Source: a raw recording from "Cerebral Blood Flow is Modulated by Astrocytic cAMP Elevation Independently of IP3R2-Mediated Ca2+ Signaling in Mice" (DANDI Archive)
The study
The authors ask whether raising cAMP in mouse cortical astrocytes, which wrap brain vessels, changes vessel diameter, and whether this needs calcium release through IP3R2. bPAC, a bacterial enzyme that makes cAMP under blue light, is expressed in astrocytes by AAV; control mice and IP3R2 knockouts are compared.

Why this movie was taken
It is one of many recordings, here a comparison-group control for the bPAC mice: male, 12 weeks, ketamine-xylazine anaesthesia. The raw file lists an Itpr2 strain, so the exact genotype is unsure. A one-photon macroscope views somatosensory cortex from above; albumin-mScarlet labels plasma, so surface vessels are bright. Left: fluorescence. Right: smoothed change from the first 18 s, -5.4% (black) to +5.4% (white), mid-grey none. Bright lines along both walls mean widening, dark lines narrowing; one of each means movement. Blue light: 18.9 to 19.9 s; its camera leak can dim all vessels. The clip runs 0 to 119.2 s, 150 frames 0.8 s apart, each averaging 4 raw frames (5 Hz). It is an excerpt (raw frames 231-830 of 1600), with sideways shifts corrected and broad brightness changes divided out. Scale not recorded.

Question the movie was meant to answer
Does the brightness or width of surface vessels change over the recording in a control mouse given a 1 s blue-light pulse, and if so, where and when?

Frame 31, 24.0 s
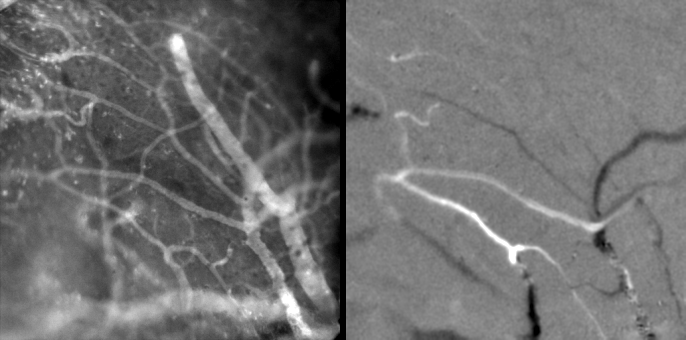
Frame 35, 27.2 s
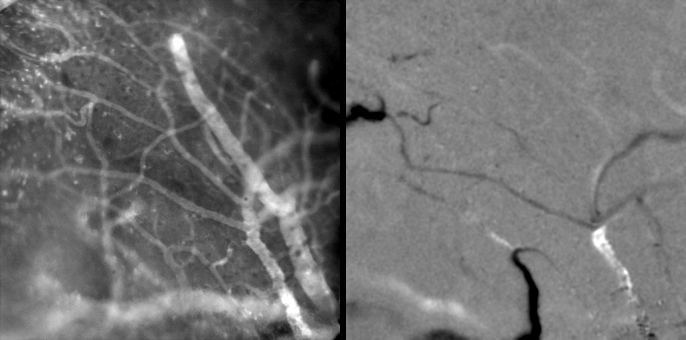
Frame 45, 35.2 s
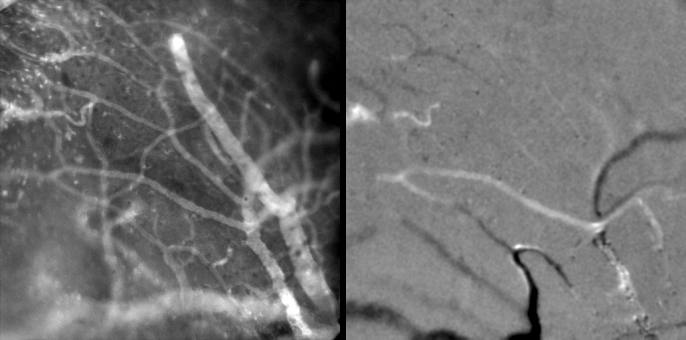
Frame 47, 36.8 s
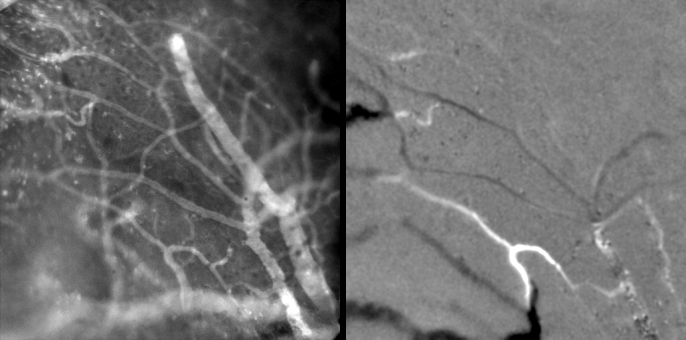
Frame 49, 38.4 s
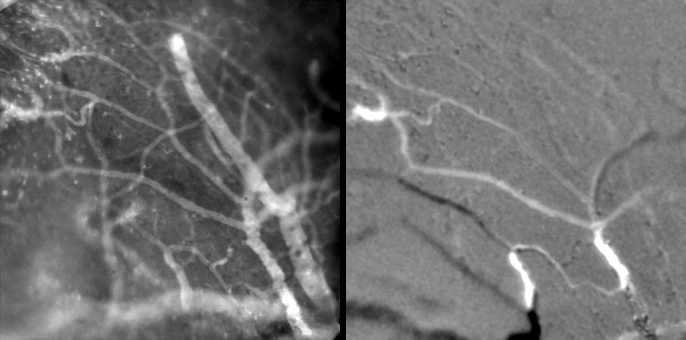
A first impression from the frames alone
The link stalls, reverses, creeps and reverses again, with its first stall starting before the light. Seen: patches move from fork to vein until about 14 s, beads nearly stand still by 16 to 20 s, and plasma enters from the vein by 23.2 to 24.0 s. Low-plasma blood leaves the fork in the opposite direction from 84.0 s. Inference: the link joins two venous territories at almost equal pressure, so small changes in either reroute drainage. The control shows that a reversal needs no immediate light trigger, which matters for reading reversals in bPAC mice. The restart soon after the pulse (by 23.2 s) remains an unproven coincidence.

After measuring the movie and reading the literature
A small brain vessel link reverses flow twice
In one anaesthetised control mouse, blood in one thin bridge between two surface vessels of the brain lost its forward motion a few seconds before a light pulse, ran the opposite way for about a minute after it, and then turned back, perhaps because both ends of the bridge drain to the same vessel.

What cannot be tested comes first: there are no raw frames, no no-light recordings and no pressure data here, so the cause of these reversals is inferred.

One thin cortical surface vessel in one control mouse reversed twice in two minutes (2 reversals, 1 link, 1 of 6 movies). Plasma is labelled, so bright and dark patches mark blood motion. In 11 of 18 time windows the patches moved more consistently than shuffled frames allow, and their signs come in three blocks: fork to long vessel (1), long vessel to fork (6), fork to long vessel (4). The other 7 windows are not significant. The first block rests on one narrowly passing window and visible streaks. The turns themselves are visible as fronts: plasma filling from the long vessel at 22.4-24.0 s, and dark blood entering from the fork at 83.2-85.6 s, pausing, then going on. A two-ended lag test backs the direction at 22-48 and 95-119 s but is uninformative at 0-14, 48-83 and 83-95 s.

The stall before light holds only in part. Directed motion is lost in the 12.8-21.6 s window, and one frame pair at 16.0-16.8 s stands still, but the pattern changes at 16.8-18.4 s and the clearest standstill, 18.4-20.0 s, straddles the pulse. A similar pair occurs at 6.4-7.2 s, so this may not be the first halt. The strong reversal follows light by a few seconds, and blue light dilates arterioles under this anaesthetic. The second, 64 s after light, has no immediate light trigger.

Could processing create this? Averaging four raw frames can hide brief reversals and blur fast flow into vertical stripes; it cannot make isolated fronts enter from opposite ends. The change panel's baseline includes part of the stall, but the raw panel gives the same signs. Shifts were at most 0.05 px, with no repeated frames. The surface projection could hide vessels joining from below. The excerpt hides earlier and later events.

Why it happens is untested. Both ends seem to drain to one confluence, which would leave little pressure across the bridge. A nearly static dark column in the fork's inlet from about 24 to 95 s may tip the balance, but the second reversal precedes its clearing by about 11 s. Link width did not change measurably.

None of 5 other movies showed a verified reversal, a weak negative because few patches are visible there. The paper could not be opened. The nearest opened work is a model of redundant vessels that stop, flow either way or oscillate. What remains new is one in vivo example, not a mechanism.

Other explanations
1) Sampling alias: against, isolated fronts enter from opposite ends and are followed over several frames. About 3% for both reversals; higher for the fast 24-48 s stretch alone, where one window hits the search limit.
2) Light contributed to the first reversal: blue light dilates arterioles in naive ketamine-xylazine mice (PMC5290324). Loss of motion begins before light, but reversed filling and the dark column begin within about 5 s after. Not excluded, about 25%.
3) Constriction or plug in the link: against, width 4.7-4.9 px throughout and flow in both directions. A plug, leukocyte or constriction in the lower vessel is not excluded; its width fits failed. About 20%.
4) Movement or focus: shift at most 0.05 px; focus not measured separately. About 1%.
5) Self-sustained oscillation by red-cell partitioning (PMC9270315): one cycle cannot test it. About 10%.

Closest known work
Nearest opened: PMC9270315 (passages), a model of three-node networks where a redundant vessel between two branches has a zero-flow state, can flow either way and may oscillate. Same: bridge layout, stop, either direction. Differs: theory, no brain vessel. Left as new: one in vivo bridge on mouse cortex doing this; no new mechanism.
PMC5290324 (passages): blue light dilates arterioles in naive ketamine-xylazine mice, veins unchanged in diameter; same confound, no reversal in passages read.
PMC10487464 (passages): same plasma label and macroscope, diameter only; no reversal matched.
PMC9606131 (passages): plasma label method; no flow-reversal passage matched.
PMC6750893 (opened, no match to search terms): red cells in simulated cortical networks.
PMC4332216 (passages): newborn pial venules over days; no reversals over seconds in passages read.
From memory only, not tested: reversals after occlusion of cortical surface or ascending vessels.

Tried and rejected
AGAINST MY READING, all kept: (a) 7 of 18 lag windows do not pass the null. (b) The two-ended lag test supports direction only at 22-48 s (r 0.91, lag +1) and 95-119 s (r 0.62-0.64, lags -2 and -1). At 0-14.4 s it shows no clear lead (lag -1 r -0.49; best 0.32 at -3), at 48-83 s none (at most 0.28), at 83-95 s none (best 0.19 at -3). (c) At 15-22 s it has the fork end leading (r 0.67, 0.62 at -2, -1), against the creep towards the fork that I read by eye. A fixed bright band near s 108-115 could also mimic that bead, so the creep claim is withdrawn. (d) Zero-shift correlation is low at 16.8-18.4 s and high at 6.4-7.2 s. (e) Junction-brightness matching was mixed: supportive at 0-14.4 s (fork 0.67 v long -0.20), 22-48 s (long 0.72 v fork 0.22) and 95-119 s (fork 0.65 v 0.06), unhelpful at 48-95 s. (f) The dark column clears 11 s after the second reversal.
Rejected: first automated screen, failed its positive control; threshold edges at 20-28 s, too noisy; lower-vessel width fits, unreliable; rec_16130182 candidate.
Not run: raw-frame kymograph, no-light recordings, separate focus test.

